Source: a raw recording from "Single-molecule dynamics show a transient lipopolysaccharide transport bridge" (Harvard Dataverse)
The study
The authors film single dye-labelled subunits (LptA, B, C, D or E) of the machine that carries lipopolysaccharide (LPS) from the inner to the outer membrane of bacteria (inferred to be live Escherichia coli), to learn how these proteins move and how long spots last. Some strains carry arabinose-inducible LptC variants or an LptC-LptA fusion; other cells have LpxC inhibited; each has controls.

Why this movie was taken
It is one of several recordings of labelled LptB, the cytoplasmic ATPase of the inner-membrane complex, in cells with the LptC-LptA fusion induced by arabinose (concentration unknown); uninduced cells are the control. The labelled subunit is inferred from strain numbers; tag and dye are unknown. Grey shows LptB fluorescence in TIRF, which lights only the cell side next to the coverslip. Cell outlines are not shown. There are 150 frames, 0.10 s apart (0 to 15.2 s), from a 41 s recording; the crop is 30.7 µm wide, 0.080 µm per pixel. It is lightly smoothed and background-subtracted, with fixed contrast and no bleach or drift correction. No stimulus is recorded. Spots can vanish by bleaching, blinking or leaving the lit zone; some may be dye on the glass. Brightness and spot counts cannot be compared between movies.

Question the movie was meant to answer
How do individual LptB spots behave over time, moving or staying in place, when the LptC-LptA fusion is induced?

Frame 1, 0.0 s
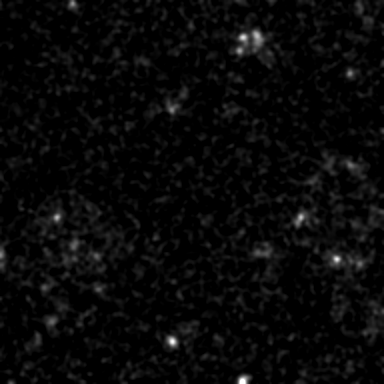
LptB is the ATPase that powers LPS export. In work on purified and cellular Lpt machinery, an LptB dimer sits on the cytoplasmic face of LptF and LptG, and its ATP hydrolysis drives LPS out of the inner membrane, through LptC and the periplasmic LptA bridge, to LptD-LptE in the outer membrane. Motion can therefore report assembly: an LptB complex free in the fluid inner membrane should diffuse, whereas one joined through LptA to LptD, which is probably held in the crowded outer membrane, should stay nearly put. Here the cells have been induced to make LptC fused to LptA, so the movie asks whether LptB carrying or meeting this fusion wanders or stays in place.

At the start, labelled LptB is sparse: about a dozen distinct spots stand out, mostly isolated, with one tight group that could be several complexes in one cell. Some spots are compact, as expected of molecules that barely moved during the exposure; others are dim and smeared, perhaps LptB diffusing or lying deeper in the lit zone. Faint haze around some spots may mark cell bodies. One frame cannot separate bridged complexes from slow free ones, or from dye stuck to the glass.

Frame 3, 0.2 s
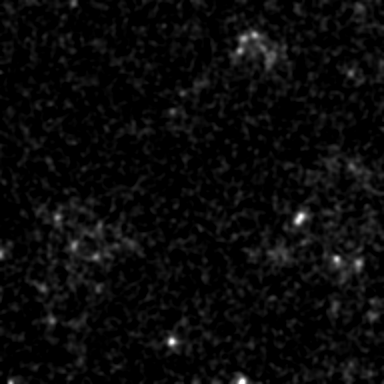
LptB now splits into two behaviours: some copies hold still while others spread quickly. The compact spots, including the isolated bright one, the neighbouring pair and several dimmer ones, keep their positions across all three frames, so whatever holds them restrains them for at least 0.2 s. That fits LptB tied through the periplasmic bridge to LptD, but slow complexes or dye on the glass would look the same this early.

By contrast, a dim patch between these cells broadens and its centre shifts by roughly a micrometre, probably LptB diffusing in the inner membrane or unbound in the cytoplasm, although different molecules appearing in turn could mimic this. In the tight group, three spots stay while signal beside them fades and haze farther along grows, suggesting bound and mobile LptB may share one cell. The spot that brightens and elongates may be two close complexes; flicker could explain its brightness.

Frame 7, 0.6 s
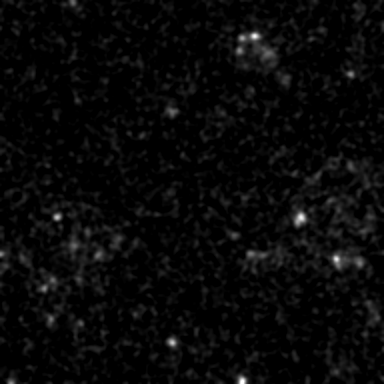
LptB remains split between a restrained pool and a fast one, and the contrast is now sharper. The bright elongated spot, the neighbouring pair and three spots in the tight group stay within roughly 0.1 µm for another 0.4 s, while the isolated spot shifts by about 0.2 µm, perhaps because it is held more loosely. Even a slow membrane complex at 0.1 µm²/s would typically wander about 0.4 µm in that time, so these LptB copies are probably held by something, whether the bridge to LptD or the glass. The elongated spot repeatedly shows two lobes, favouring two held complexes side by side over one brightening molecule.

The fast signal keeps rearranging within a strip a few micrometres long, about the size of one cell, and gathers toward one end by 0.6 s. Spreading over micrometres in a single frame is too quick for most membrane transporters but expected of soluble proteins, which diffuse at about 3 to 11 µm²/s in E. coli cytoplasm (PMC9374337). I now lean toward LptB free in the cytoplasm, not yet docked on LptF and LptG, though several molecules or deeper fluorescence could contribute. No held spot clearly lets go.

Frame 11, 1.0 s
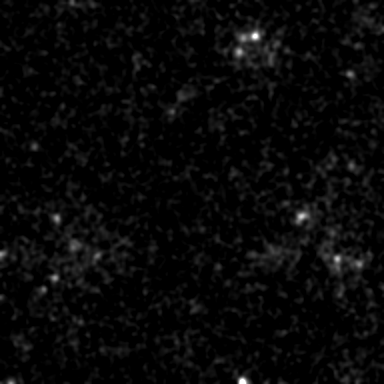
One held LptB copy is lost here while most of the restrained pool stays put. The isolated spot well away from the other cells is compact until 0.7 s, dims in place at 0.8 s, leaves only a dimmer, broader smear about 0.2 µm away at 0.9 s and is gone by 1.0 s. That order could mean LptB came free, perhaps as its bridge broke, and then diffused. A dye going dark while mobile LptB passed nearby would look much the same, and the shift is small, so this is only a weak candidate for release.

Disappearance alone is weak evidence: one member of the neighbouring pair nearly vanishes at 0.7 s and returns in place by 0.8 s, probably by blinking. The two-lobed spot and the three in the tight group also hold position, extending their restraint to 1.0 s.

The fast LptB still fills the same cell-sized strip without settling, consistent with confinement inside one cell. A compact spot near it lasts only the 0.8 s frame, too brief to call docking.

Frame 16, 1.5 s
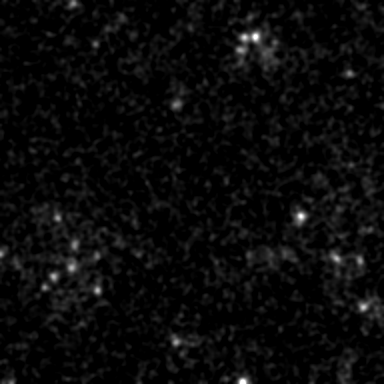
The restrained pool regains members and a third kind of motion appears. The isolated LptB that was lost by 1.0 s shows again as a compact spot at 1.5 s, about 0.2 µm from its old place, so its disappearance looks more like blinking than release. In the looser group, a compact LptB appears at 1.1 s where none stood out at 1.0 s, then keeps its place through 1.5 s. That could be capture of LptB by a held complex, but no approach is visible and the same site was faintly lit in the first few frames, so a dye leaving a dark state in an already held molecule fits better.

Elsewhere, a faint smear below the tight group gives way to a compact LptB spot by 1.3 s, which brightens at 1.4 s and edges only a few tenths of a micrometre by 1.5 s. If this is one molecule, it is slower than the cell-filling LptB but looser than the held spots, perhaps docked on LptF and LptG without a bridge to the outer membrane.

The tight group's three spots and the neighbouring pair remain held, and fast LptB still fills its strip. Other spots first seen at 1.5 s cannot yet be judged.

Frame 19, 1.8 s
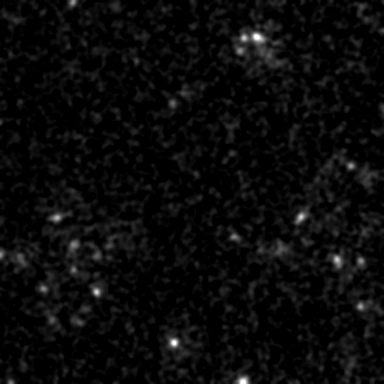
LptB molecules are switching between blurred and compact states while most of the restrained pool stays held. The isolated LptB, back since 1.5 s, blurs at 1.6 s, re-forms at 1.7 s and is bright and sharp at 1.8 s, within about 0.3 µm throughout. Recovery at the place where it had been lost argues that it never left: a blinking dye or axial movement explains the sequence more simply than a newcomer settling into a held complex.

The looser LptB below the tight group smears toward the same neighbouring haze at 1.6 s, then reappears compact about 0.3 µm from its 1.5 s position. This supports limited roaming, such as an unbridged membrane complex, though exchange of molecules remains possible.

In the looser group, one compact LptB fades by 1.7 s without a traceable departure, so bleaching or blinking is as likely as release. Two faint spots that drop out at 1.6 s sit at sites already lit in earlier frames, which again suits blinking. The fast LptB still rearranges within its strip.

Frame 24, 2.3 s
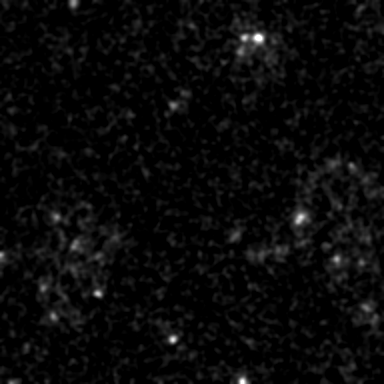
Most restrained LptB stays restrained. The tight group's three spots, the neighbouring pair and the two-lobed spot (its lobes clearest at 2.0 s, roughly 0.5 µm apart) keep their places to 2.3 s, while the isolated LptB that recovered and sharpened earlier now stays within about 0.3 µm for another 0.5 s. Lasting restraint favours a held complex there over passing diffusion, though dye on the glass remains possible.

The looser LptB below the tight group blurs at 1.9 s but returns to almost the same site from 2.0 to 2.3 s, so my roaming reading was too strong; a confined molecule that blinks, with mobile LptB passing nearby, fits at least as well.

A better candidate for loose docking is the LptB below the pair, which alternates between compact and spread and moves roughly 0.4 µm as the held spots stay put, perhaps an unbridged membrane complex, although exchange of molecules could contribute. The fast LptB keeps redistributing within its strip without settling into a lasting spot.

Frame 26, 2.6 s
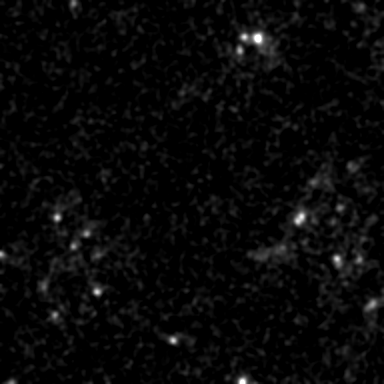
Some LptB leaves the visible restrained pool while most of it stays held. The confined LptB below the tight group is compact at 2.3 s, a dim streak at 2.4 s and only diffuse haze by 2.6 s. Release from a held complex could spread its light this way, but so could dye loss over passing mobile LptB, and this molecule has blinked before.

In the looser group, one smear gives way by 2.6 s to two compact spots about 1.4 µm apart, a possible settling of mobile LptB that needs later frames to confirm.

The tight group's three spots and the neighbouring pair hold, and the two-lobed spot keeps its roughly 0.5 µm separation, further support for two held complexes. The LptB below the pair shifts about another 0.5 µm and elongates, strengthening the case for an unbridged membrane complex. Fast LptB draws toward mid-strip, then fills it again.

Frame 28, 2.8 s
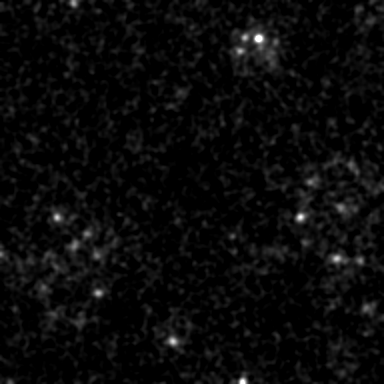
One of the two complexes in the two-lobed LptB spot fades while its partner stays held. Both lobes are clear at 2.6 s. At 2.7 s the lower one is only a smear beside its bright neighbour, and at 2.8 s a single compact spot remains within about 0.15 µm of the upper lobe's place. This independent fading strengthens the reading of two molecules. Bleaching or blinking explains it as well as release, since no departing LptB can be followed.

In the looser group, two LptB spots that appeared by 2.6 s keep their places for 0.2 s, modest support for restraint, and a third gathers from a smear nearby and stays put from 2.7 to 2.8 s.

The fast LptB spreads wider in its strip at 2.7 s and is mostly faint haze at 2.8 s, probably through bleaching or movement deeper into the cell; nothing shows it being captured. The tight group's three spots, the neighbouring pair and the isolated LptB remain held.

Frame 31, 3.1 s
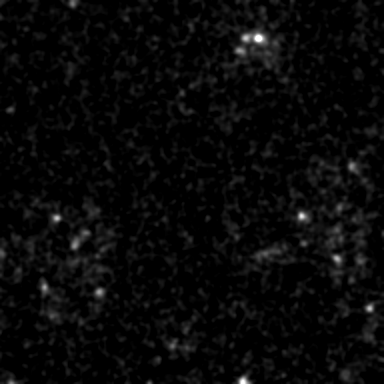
The isolated LptB leaves the visible restrained pool for a second time. It is sharp at 2.8 s, widens at 2.9 s, sits about 0.2 µm away at 3.0 s, and is only a low smear by 3.1 s. Loosening before loss is what release from a held complex might look like, but this molecule already faded at 0.8 to 1.0 s and came back, so a dark dye over mobile LptB is at least as likely.

The opposite sequence occurs in the LptB below the neighbouring pair: a patchy smear at 2.8 s becomes a sharp spot by 3.1 s within about 0.3 µm. This wanderer is perhaps becoming restrained, though it has alternated before.

Fast LptB returns to its strip as a streak several micrometres long at 2.9 s, draws in at 3.0 s and lengthens again. My suggestion that it had bleached now looks less likely than passage out of the lit zone, unless another molecule replaced it. The tight group's three spots persist; one member of the pair dims.

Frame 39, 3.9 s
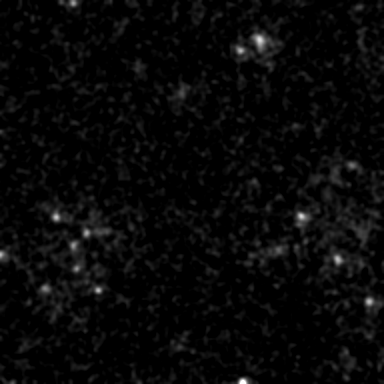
One LptB complex in the tight group leaves the visible restrained pool. It sits beside the brightest spot through 3.5 s, then is absent at 3.6, 3.8 and 3.9 s. This abrupt loss without earlier loosening suits bleaching or a long dark state better than gradual release. Its brightest partner, whose light now centres a few tenths of a micrometre from where it began, dims and spreads by 3.9 s; two close complexes lighting in turn could shift it like this. The third spot stays held. One member of the neighbouring pair holds while the other is nearly dark at 3.9 s, and the isolated LptB flickers only weakly at 3.4 and 3.5 s.

The LptB below the pair was not becoming restrained, as I suggested at 3.1 s. It slips about 0.4 µm away from the pair by 3.4 s, blurs, then travels about 0.8 µm back and sharpens by 3.9 s. That continuous roaming supports an LptB complex diffusing in the inner membrane, probably without a bridge to the outer membrane.

In the looser group, an elongated signal resolves into two compact LptB spots, suggesting two neighbouring complexes; another compact spot at 3.9 s is too new to call captured. Fast LptB still fluctuates within its strip.

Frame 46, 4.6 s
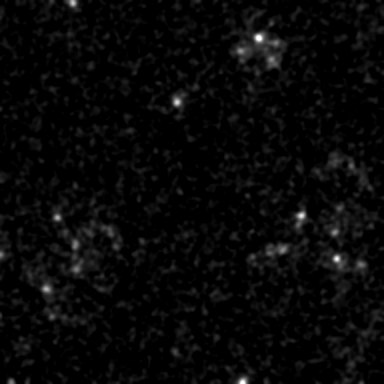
LptB is entering and leaving the visible compact state while a held core persists. Below the tight group, diffuse signal at 3.9 s gathers into a compact LptB by 4.1 s that stays within about 0.3 µm to 4.6 s. This looks like mobile LptB being restrained, but the site lies within about 0.3 µm of the one occupied from 1.3 to 2.4 s, so a recovering dye in an already held complex is at least as likely.

In the looser group, the LptB held since 1.1 s now goes: it stays in place through 4.4 s, nearly fades at 4.5 s and is gone by 4.6 s. Over three seconds in one place is real restraint, though a slow creep of a few tenths of a micrometre hints at a loose tether; an ending in place suits bleaching or blinking as well as release. The LptB roaming below the pair shifts about 0.3 µm, blurs at 4.3 s and is lost by 4.4 s, so its fate is unknown.

The tight group's brightest LptB sharpens again close to its old site, so its spreading at 3.9 s was not lasting release. Its neighbour broadens by 4.6 s. Fast LptB breaks into brighter patches within its strip, too briefly to show docking.

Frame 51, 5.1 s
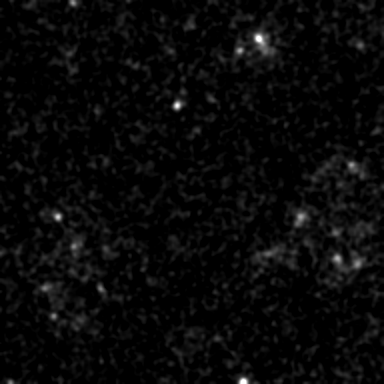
Compact LptB states recur at sites used before while a core stays restrained. In the looser group, the LptB that vanished at 4.5 to 4.6 s lights again at 4.8 s in the same place and persists, dimmer, to 5.1 s, so its loss was probably a blink. The lower lobe of the two-lobed spot, faint since 2.7 s, is also clearly back by 4.8 s, which argues against release there too. In a hazy patch beyond the fast strip, a compact LptB emerges at about 4.6 s and, despite smearing at 4.9 and 5.0 s, stays within about 0.2 µm to 5.1 s. Diffusing LptB joining a held complex would look like this, though a recovering dye would too.

The LptB below the tight group fades and spreads at 4.7 to 4.9 s, then sharpens within about 0.3 µm of its earlier site. A full second of such confinement argues against its blurring being true release; a blinking dye or mobile neighbours fit better.

In the neighbouring pair, one LptB creeps about 0.3 µm toward its stationary partner, perhaps a loosely tethered complex. In the tight group, the brightest and left-hand LptB hold while nearby signal smears between them and rearranges. Fast LptB still roams its strip without docking visibly.

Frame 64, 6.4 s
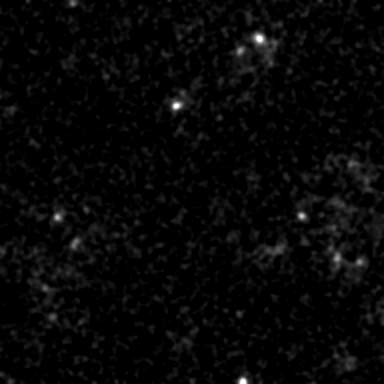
LptB's held pool survives largely intact while blinking sites come and go. Near the isolated LptB's old place, a streak at 5.3 s gives way to a compact LptB that keeps its position at 5.5 and 5.7 s, then is gone by 6.0 s. It lies about 0.3 to 0.5 µm from where the isolated LptB was last held, so this may be the same slowly shifting molecule lighting again rather than a new visitor. The two-lobed spot's lower lobe shines again up to 5.9 s and is absent from 6.0 s; its earlier return shows that its first fading was not release.

Of the neighbouring pair, the LptB that crept inward shifts about 0.2 µm back out by 5.5 s and then stays to 6.4 s. A reversible excursion fits a loose tether better than steady travel. The LptB in the hazy patch beyond the strip disperses into haze by 6.4 s, so its restraint may have ended, though dye loss over mobile neighbours fits too.

The brightest and left-hand LptB of the tight group hold while signal beside them keeps rearranging. Fast LptB keeps redistributing in its strip without visible docking.

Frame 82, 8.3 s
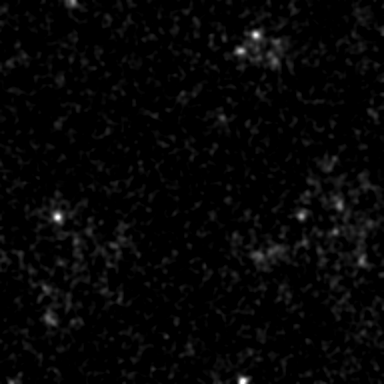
LptB's restrained pool turns over, mostly at sites already in use. In the neighbouring pair, the member that had stayed fixed is compact until 6.8 s and gone from 6.9 s, while its looser partner remains. The tighter-held copy vanishing first, in place and within one frame, suits bleaching or a dark state better than a weakening tether. A compact LptB stands out about 2 µm away at 7.0 s and keeps its place within about 0.15 µm to 8.3 s, despite changing brightness. It might be capture by a bridged complex, but it lies at the very site lit in the hazy patch from about 4.6 to 5.3 s and no approach is seen, so a recovering dye is more likely.

The LptB below the tight group holds to 7.3 s, fades into haze by 7.7 s and has left its site by 8.0 s. A dim spot about 1 µm away at 8.0 s lies where haze already sat, so it is weak evidence for release.

The tight group's brightest LptB vanishes at 6.7 s and returns by 7.0 s within about 0.3 µm, which suits blinking, perhaps of two close complexes. Fast LptB still spreads within its strip.

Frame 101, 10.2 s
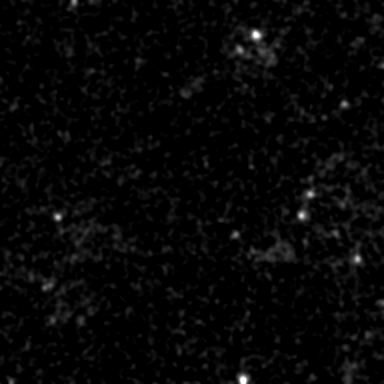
LptB goes on trading members between its visible mobile and restrained pools. Far beyond the strip's neighbours, a compact LptB seen at 8.6 s lies about 1 µm away by 8.9 s, in steps that a roaming membrane complex could make. No compact spot is visible for the next two frames, and one then appears another 2 µm away at 9.2 s and stays within roughly 0.5 µm to 10.2 s. Crossing 2 µm in 0.3 s would need diffusion of several µm²/s, much faster than the steps before it, so two separate molecules are more likely than one that approached and was tethered.

A new LptB stands out by 9.6 s, under 2 µm from the held LptB nearest the strip, and jitters about 0.3 µm while that neighbour stays fixed, perhaps through a loose tether. Another nearby is present at 8.3 s, missing at 8.9 s, back in place from 9.2 to 9.9 s, then gone at 10.2 s. That suits blinking, or repeated use of one site.

The tight group's left-hand LptB dims slightly at 8.9 s without leaving its place. Its brightest member holds, and fast LptB keeps roaming its strip.

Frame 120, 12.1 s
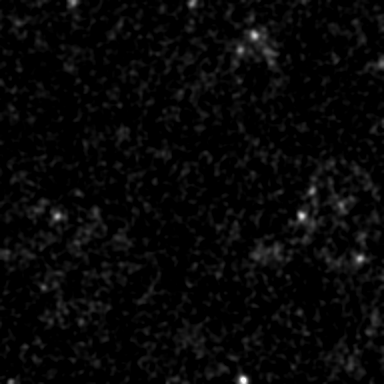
LptB's restrained core mostly keeps its place, and gaps in its signal look more like blinking than release. The held LptB nearest the strip dims at 10.5 s, recovers, and stays within about 0.1 µm to 12.1 s. Its jittery neighbour fades and blurs from 10.8 s, sharpens again near its old place at about 11.6 s, and by 12.1 s sits dimly about 0.5 µm farther off. That contrast rules out shared drift and fits a looser tether, unless a second molecule appeared.

The nearby site that went dark at 10.2 s lights again by 10.5 s and flickers within about 0.2 µm. On the strip's other side, an LptB bright at 10.5 s is missing at 10.8 and 11.2 s, returns faintly in place at 11.5 s, then is lost. Both suit blinking, though repeated binding at one site remains possible.

The far LptB that appeared at 9.2 s weakens after 10.5 s and is gone by 11.8 s, so its stay was only about two seconds. Fast LptB gathers briefly at one end of its strip at 10.8 s, then spreads again without docking visibly.

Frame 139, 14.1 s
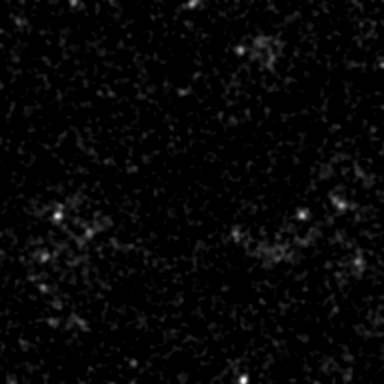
LptB gives its most vivid appearance yet, but at a site that was already in use. Just beyond one end of the fast strip, no distinct compact LptB is present at 12.4 s. One is bright by 12.8 s, is brighter at 13.1 s, falls to well under half that brightness by 13.5 s, and keeps its place within about 0.15 µm to 14.1 s. The same spot, within about 0.1 µm, was lit at 10.2 to 10.5 s and briefly near 3.0 s. Strict restraint suits LptB in a bridged complex or dye on the glass, and the repeated lighting favours a resident molecule recovering from a dark state, or a site bound again, over a first capture. LptB works as a dimer, so losing one of two dyes could explain dimming without movement, though ordinary flicker might.

The held LptB nearest the strip stays fixed, while its jittery neighbour, having edged farther away, is lost by 12.8 s. At the flickering site nearby, a second LptB is resolved roughly 0.7 µm away at 13.8 and 14.1 s, which favours two molecules there.

The tight group's brightest LptB dims by 12.8 s and leaves only haze at its site; it has blinked before, so release is not established. The left-hand LptB holds.

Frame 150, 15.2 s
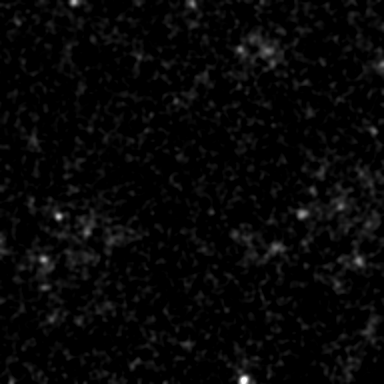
LptB keeps its restrained core to the end of this record. Just beyond the end of the fast strip, the latest LptB to light up is bright again at 14.3 s, dims, re-sharpens at 14.8 s and is only haze by 15.2 s, always within about 0.2 µm. Because it re-brightened, permanent loss of one dye from an LptB dimer no longer explains its earlier dimming; blinking or axial movement fits better, as the site's earlier flashes already suggested.

The held LptB nearest the strip stays within about 0.1 µm, as a bridged complex or dye on the glass would. So do the tight group's left-hand LptB and the brightest spot of the looser group, both visible throughout the 15 s. The flickering site's second LptB is not clearly resolved after 14.1 s, but the site lights again in place at 14.7 and 15.0 s, suiting blinking or reuse. The isolated LptB has not been seen since 5.8 s, so the only spot still lit near that side is the unvaryingly bright one cut off by the edge of the field, which may be dye on the glass. Fast LptB still roams. Without uninduced cells, this mix cannot be credited to the LptC-LptA fusion.

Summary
In other work, LptB sits under LptF-LptG and uses ATP to push LPS through LptC and LptA to LptD-LptE. A complex bridged to the outer membrane should barely move, and an unbridged one should roam. In another envelope system, an inner-membrane protein coupled to an outer-membrane one did lose its free motion (PMC5852019).

Labelled LptB showed three behaviours here. A restrained pool stayed within about 0.1 to 0.3 µm; three spots inside cell groups were visible almost without a break from 0.0 to 15.2 s. An intermediate LptB below the neighbouring pair moved up to about 0.8 µm between 1.5 and 4.3 s, at roughly 0.1 µm²/s, probably as an unbridged membrane complex. Fast LptB filled a cell-sized strip throughout and is perhaps cytoplasmic; fainter rod-shaped haze marks many other cells.

Much of the apparent turnover was blinking. The isolated spot was lost by 1.0 s, returned at 1.5 s, faded at 3.1 s and lit once more nearby at 5.4 to 5.8 s. The two-lobed spot's lower lobe faded by 2.8 s, returned at 4.8 s and went out at 6.0 s. Compact spots that appeared at about 4.1, 7.0 and 12.8 s all sat at sites lit earlier. One tight-group member was lost at 3.6 s and one of the neighbouring pair at 6.9 s, both abruptly, without returning. The one possible approach, from 8.6 to 9.2 s, was probably two molecules.

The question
The movie answers partly. Individual LptB spots mostly stay in place while visible, and a minority roam or spread quickly. The frames at 0.0, 1.8, 3.1, 8.3 and 15.2 s show this best: the left-hand tight-group spot, the brightest spot of the looser group and the surviving lobe of the two-lobed spot keep their sites, while signal in the fast strip rearranges. The frames at 1.8 and 3.1 s catch the roaming LptB about 0.7 µm apart.

Spot lifetimes are not settled, because bleaching, blinking and exchange resemble release and capture, and some fixed spots may be dye on glass. Nor can the behaviour be credited to the LptC-LptA fusion: one recording of uninduced cells also holds LptB spots fixed for 15 s, most on cells but one clearly off any cell.

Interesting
1. Fast LptB stays in one cell-sized strip for 15 s without visibly docking, and its light falls only slightly. It could be ATPase not bound to LptF-LptG. Confidence is moderate that it is fast and confined, low that it is cytoplasmic. Shorter, stroboscopic exposures, cell outlines, and LptB mutated at its LptF-LptG contact would test this.

2. Three restrained LptB spots lie within about 1.7 µm in the tight group at 0.0 to 3.1 s, beside persistent haze. Bridges may cluster, or this cell may simply carry more label. Confidence is good for the grouping, low for true clustering. Two-colour imaging with LptD and comparison with random placement inside outlined cells would tell.

3. Some LptB jitters or creeps beside a fixed neighbour: by about 0.3 µm in the pair at 4.6 to 5.5 s, and by up to about 0.8 µm near the strip at 9.6 to 12.7 s, so drift cannot explain it. The moving complex could have a looser tether, or an incomplete bridge. Confidence is low to moderate, since dim spots localise poorly and molecules may exchange. Brighter dyes, fixed-cell localisation error, and LptA or LptD depletion would test it.

